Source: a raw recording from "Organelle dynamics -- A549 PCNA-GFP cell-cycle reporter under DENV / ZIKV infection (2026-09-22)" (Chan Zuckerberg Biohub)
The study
Live A549 human lung adenocarcinoma cells, endogenously tagged with PCNA-GFP (a cell-cycle reporter that marks DNA replication foci in S phase), were left uninfected or infected with Dengue or Zika virus at MOI 5, then imaged in 3D on the mantis label-free and light-sheet microscope. Seeding was 70,000 cells per well.

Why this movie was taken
It is one of 28 fields of the Zika virus condition, in a collection made to compare organelle and cell-cycle dynamics across conditions (28 fields each, one well per condition). It was not chosen for what it shows and may be uneventful. Left panel: PCNA fluorescence (white), the archive's projection, which may not span the cells' whole depth; gamma 0.55, and the brightest parts can saturate. Right panel: label-free phase of the same field, one plane. No channel reports which cells are infected. 91 frames, 30 min apart, 3 h to 48 h after infection; 0.227 µm per pixel. Bleaching, drift and focus are uncorrected. Fields of one well can overlap, so they are not independent replicates.

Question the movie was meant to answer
In a culture exposed to Zika virus, how do the PCNA signal, the cell cycle and the shape and number of cells behave over time, and do they differ from uninfected or Dengue-infected cultures?

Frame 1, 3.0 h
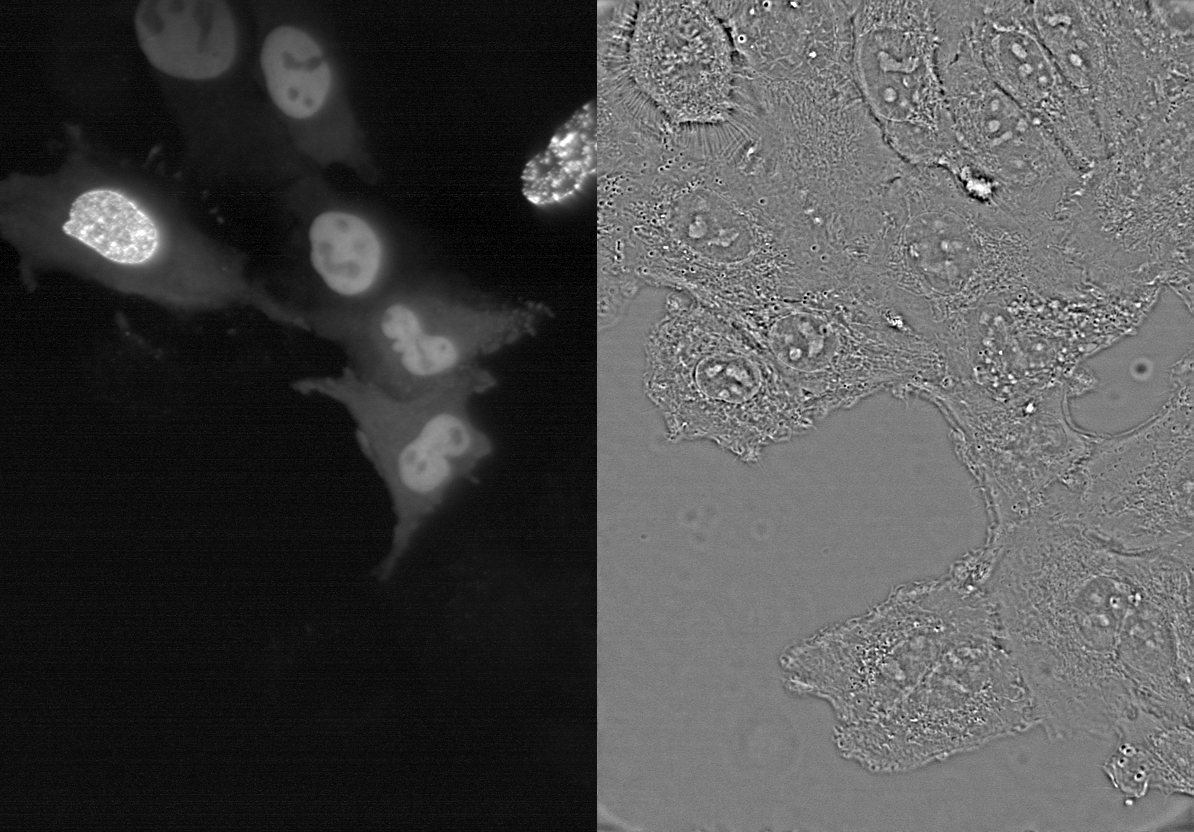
These A549 epithelial cells are cycling in a patchy monolayer next to bare substrate, with GFP on their own PCNA, the sliding clamp that tethers DNA polymerase. Outside S phase the clamp is mostly diffuse in the nucleoplasm; during replication it loads onto DNA and gathers into foci whose pattern shifts from fine and scattered, to the nuclear and nucleolar rims, to a few large clumps in heterochromatin. Zika is known to replicate its RNA on ER membranes in the cytoplasm, so any effect on this nuclear clock would be indirect, through stress, arrest or death.

At 3 h, two of the seven labelled nuclei are replicating DNA. One carries dense foci plus a lined nuclear rim, suggesting mid S; the other, cut by the field edge, has coarser clumps, probably mid to late S. The other five hold smooth PCNA that spares the nucleoli, so they are in G1 or G2, which PCNA alone does not separate. Two of these are deeply lobed, possibly misshapen or paired nuclei. Many cells with clear nuclei in phase show little or no PCNA-GFP, so the reporter covers only part of the culture. One unlabelled cell has drawn in, leaving retraction fibres, perhaps before mitosis. The rest are spread, with no obvious virus damage, and infection of individual cells is unknown.

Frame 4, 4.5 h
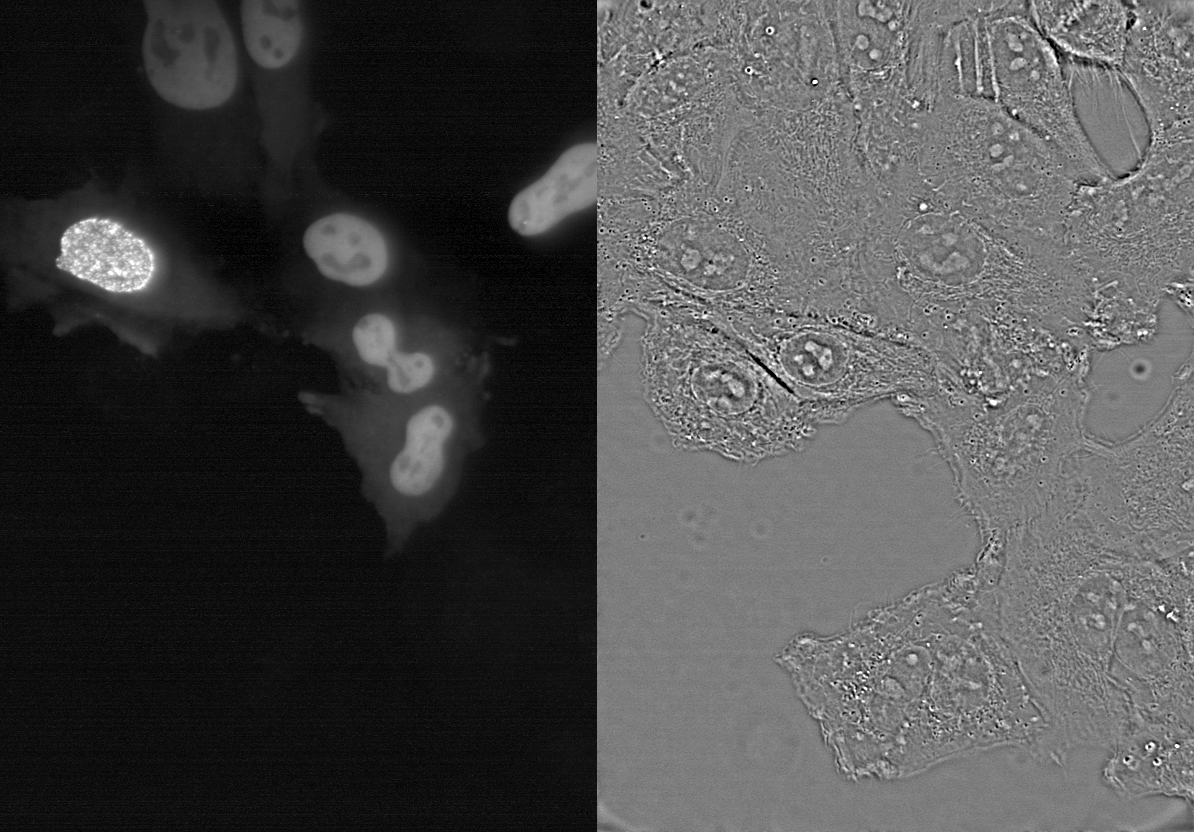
The cell at the field edge completes DNA replication. Its coarse PCNA clumps are still present at 3.5 h, but by 4.0 h the nucleus is almost smooth, and by 4.5 h only a small spot or two remains at its tip. The clamp has been unloaded as the last replicons finished, so this cell was in late S and has now entered G2. The other replicating nucleus stays full of foci with a lined rim throughout, so it remains in S, probably mid S.

The two lobed nuclei change shape with smooth PCNA. One narrows to a thin bridge between two lobes while its neighbour loses its notch and elongates, probably as cytoskeletal forces mould them during movement; this is not mitosis.

The drawn-in unlabelled cell probably divides. By 3.5 h a cleft separates a drawn-in body from another cut by the field edge, by 4.0 h the two lie flat against each other, and by 4.5 h the nucleus in view holds many small nucleoli, as when they re-form after mitosis. Elsewhere a cell pulls back, opening a gap crossed by retraction fibres. Nothing here points specifically to Zika.

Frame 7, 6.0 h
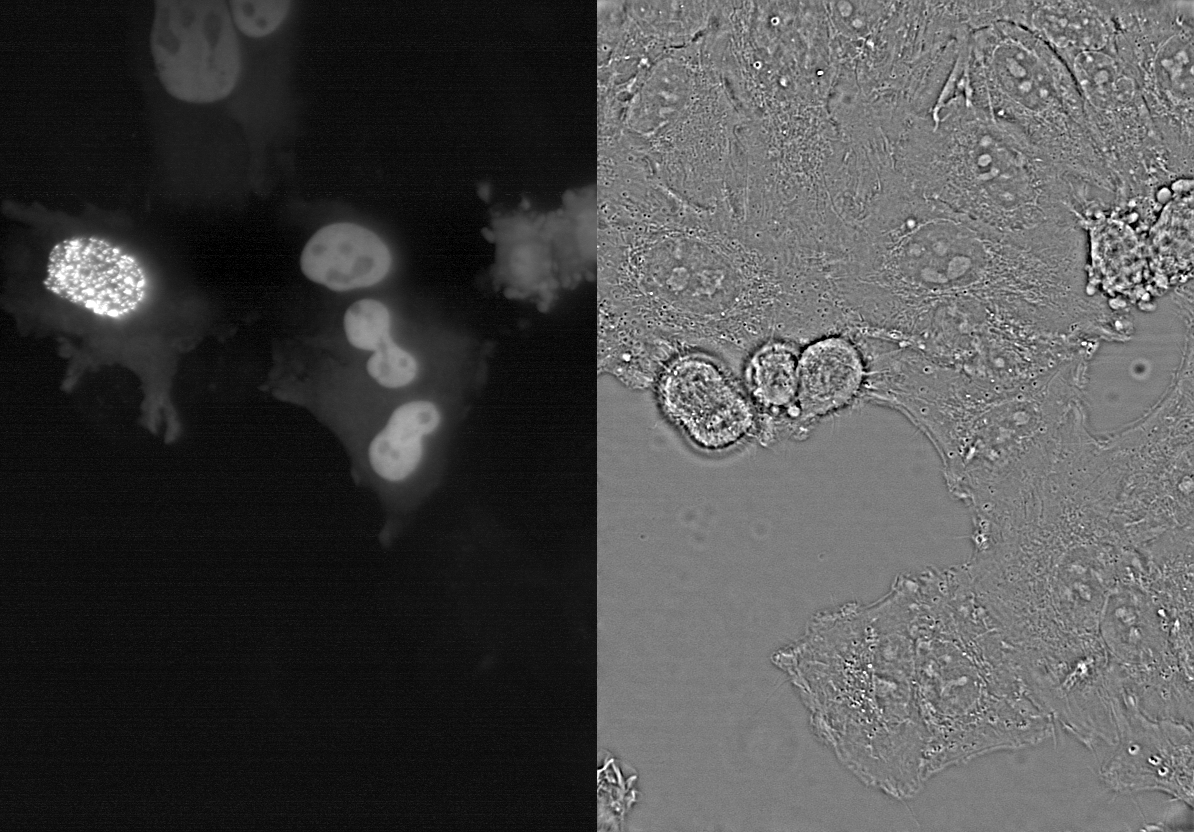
The cell that finished replication by about 4.5 h now passes through mitosis. By 5.5 h it has balled up, and PCNA fills the whole cell without nucleolar gaps, consistent with nuclear envelope breakdown; a faint PCNA-poor band crosses it, probably the metaphase plate. At 6.0 h it is two-lobed and heavily blebbed, with PCNA throughout. Fast blebbing cytokinesis fits best, though the blebs alone would also fit apoptosis and the field edge hides part of it. G2 lasted only about an hour.

Two neighbouring unlabelled cells at the patch margin also round up. One rounds by 5.5 h and is replaced by two touching round bodies at 6.0 h, probably new daughters of unequal apparent size; the other is round by 6.0 h, probably entering mitosis.

The remaining replicating nucleus keeps PCNA on DNA, but its foci become coarser and better separated, suggesting progress toward later S. The lobed nuclei stay smooth and joined, and spreading cells close the earlier gap. Continued cycling argues against a general early block, though infection is unknown.

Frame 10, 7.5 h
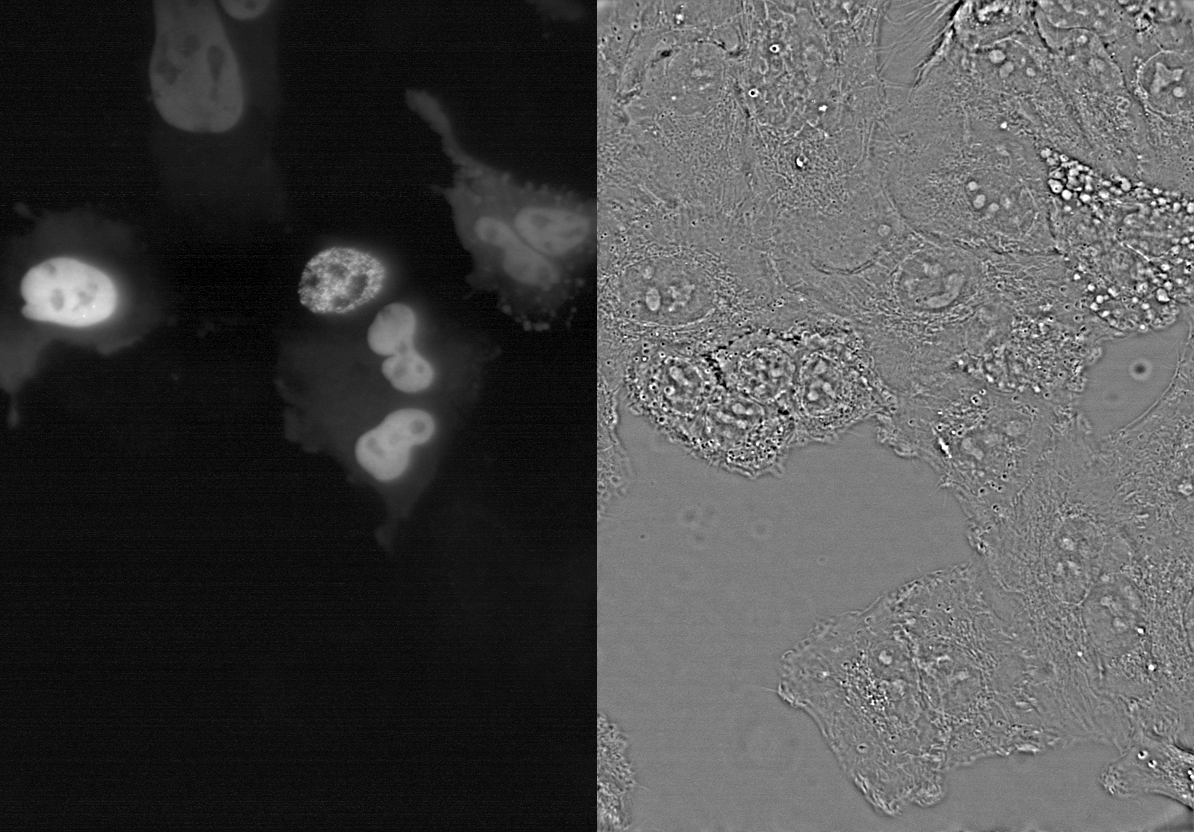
Two labelled cells pass through opposite ends of S phase. The nucleus I called mid S at 3 h has larger, sparser PCNA clumps at 6.5 h, then by 7.0 h an intense diffuse pool with only a few specks. The clamps have been unloaded, so this cell has finished replication, or nearly so, and is entering G2. The oval nucleus beside the lobed pair, smooth at 6.0 h, gains faint foci at 6.5 h and is packed with them by 7.0 h as its diffuse signal falls. Clamps are loading as origins fire, which places it in G1 before.

The blebbing cell was dividing, not dying: it respreads and two nuclei refill with PCNA by 7.0 h, consistent with reformed envelopes importing it. Its short G2 therefore appears real.

The round unlabelled cell also divides by 6.5 h, and four daughters flatten at the margin with nucleoli re-formed. The lobed nuclei stay smooth. In this field, virus exposure has blocked neither S entry nor division so far.

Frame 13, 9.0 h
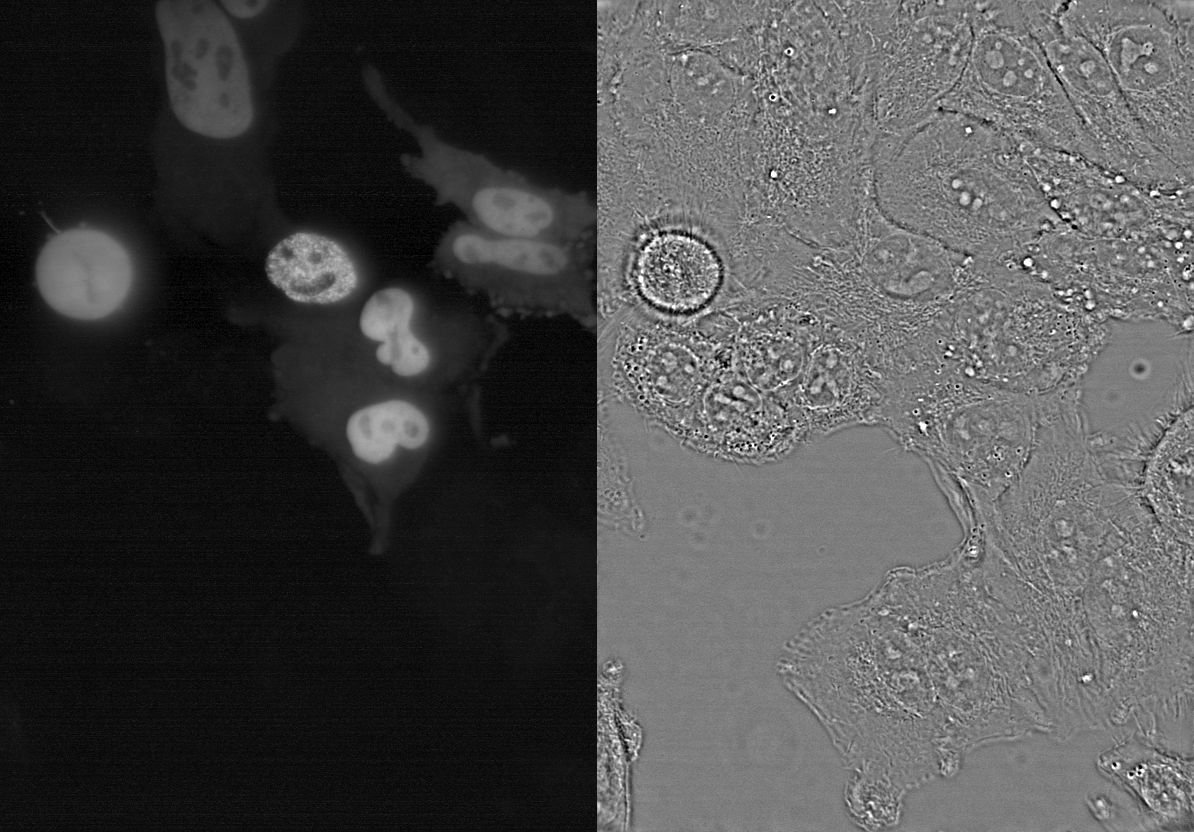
The brightest labelled cell passes from the last traces of replication to mitosis in about 1 to 1.5 h, the second short G2 in this field. It still holds a few PCNA specks at 7.5 h and none at 8.0 h, so S phase ended slightly later than I said. At 8.5 h its nucleolar gaps blur, probably as nucleoli disassemble in prophase. By 9.0 h it is a sphere with PCNA dispersed throughout and a dark central band, probably the metaphase plate seen edge-on: the envelope has opened and condensed chromosomes exclude the unloaded clamp.

The newly replicating nucleus keeps dense fine foci, increasingly lining its nucleolar gaps, consistent with early S moving toward mid S. The labelled daughters flatten and their nuclei sharpen with clear nucleoli, as expected of G1. The lobed nuclei remain smooth.

An unlabelled cell at the field edge draws in, leaving retraction fibres, perhaps before mitosis. Another rounds at 8.0 h, then blebs and partly respreads; division or injury could explain this.

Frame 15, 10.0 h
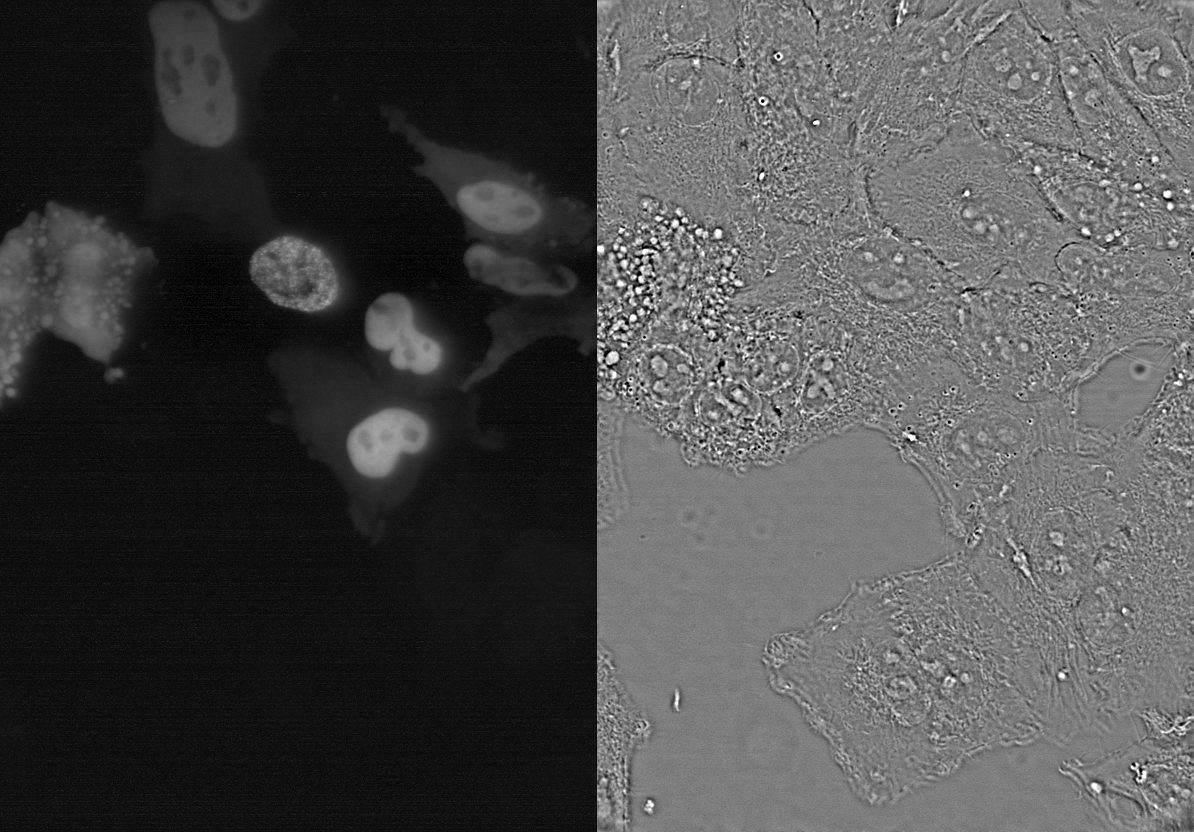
The brightest labelled cell completes anaphase and begins splitting into two between 9.0 and 9.5 h. The halves separate on either side of the former dark band, supporting its reading as a metaphase plate. Blebs cover both halves at 9.5 h, probably where cortical actomyosin tension squeezes cytoplasm past weakly anchored membrane. By 10.0 h the pair flattens, with many round protrusions remaining. PCNA still fills both cell bodies, with only vague brighter patches, so nuclear import has not clearly resumed. The earlier labelled division passed through a similar blebbing stage and recovered, so this looks like mitotic exit rather than death.

The replicating nucleus stays packed with fine foci along its rim and nucleolar borders, about 3 h after they became dense, consistent with early to mid S. Its dimming at 10.0 h could be focus or bleaching. The lobed nuclei remain smooth.

The drawn-in edge cell is no longer rounded by 9.5 h; whether it divided out of view is unknown. Neighbouring cells spread and narrow the gap beside it.

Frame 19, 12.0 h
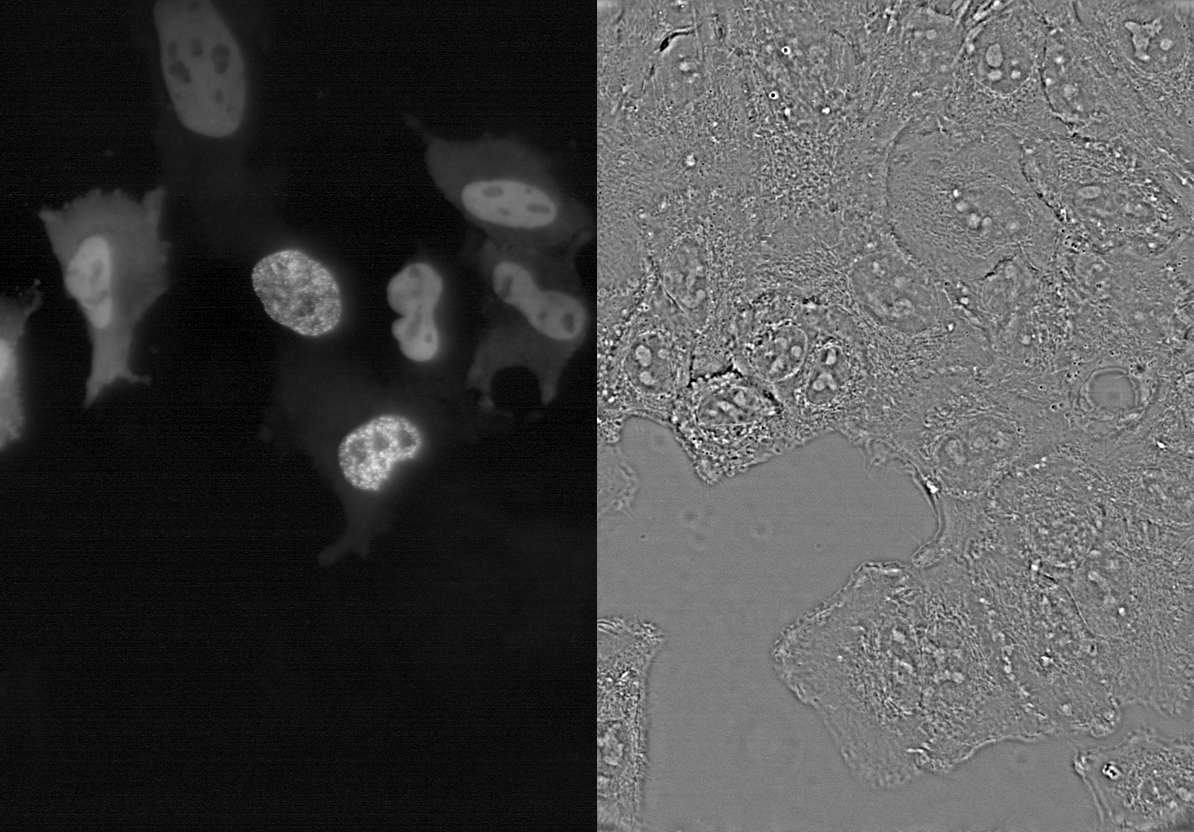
Another labelled cell enters S phase. The notched nucleus below the bilobed one is smooth at 10.5 h, then packed with bright PCNA foci at 11.0 h, so clamps loaded within about 30 min as origins fired, placing it in G1 before. Some foci are surprisingly coarse at first, then more even by 12.0 h. The oval nucleus remains in S about 5 h after its foci became dense, and its signal recovers, so the 10.0 h dimming was not a lasting loss of PCNA.

The blebbing pair has completed mitosis. One daughter's nucleus concentrates PCNA around nucleolar gaps by 10.5 h, implying a sealed envelope and resumed import; the daughters separate, and its blebs disappear by 12.0 h as it spreads and extends a tail.

An almost unlabelled cell draws in on retraction fibres at 11.0 h with a central chromosome-like band, then appears as two flattening cells by 11.5 h, probably a rapid division. Neighbours shrink the monolayer gap to a small round hole, which labelled cytoplasm now borders. Cycling continues, with no visible Zika-specific damage.

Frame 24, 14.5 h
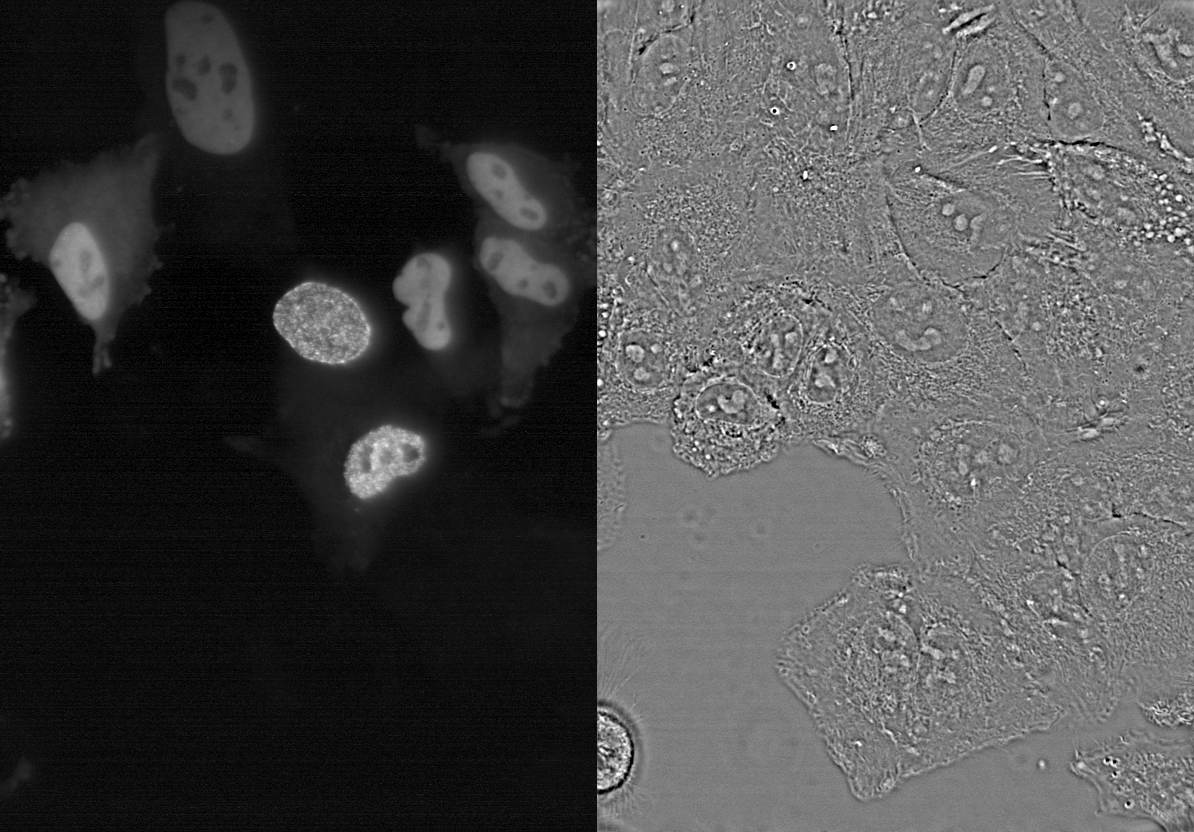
The oval nucleus advances into mid S phase: PCNA increasingly outlines its rim from 13.5 h while fine foci persist inside, as expected when replication reaches the chromatin beneath the envelope. About 7.5 h after its foci became dense, this is steady progress rather than an obvious stall. The notched nucleus stays packed with foci between clear nucleolar gaps, so it is still replicating, probably early in S. The labelled daughters keep smooth nuclear PCNA, consistent with G1, and one nucleus loses its fold as it settles into an oval. The lobed nucleus also stays smooth.

Neighbouring cells seal the small monolayer hole by 12.5 h, and labelled cytoplasm spreads across it. A nearly unlabelled cell at the field edge, spread until 13.5 h, rounds into a sphere with retraction fibres by 14.5 h, probably entering mitosis, although detachment or injury is possible.

One labelled upper cell draws in an edge and gains refractile granules, perhaps vacuoles or lipid droplets. Zika can induce vacuoles in other cells, but this is not specific evidence of infection.

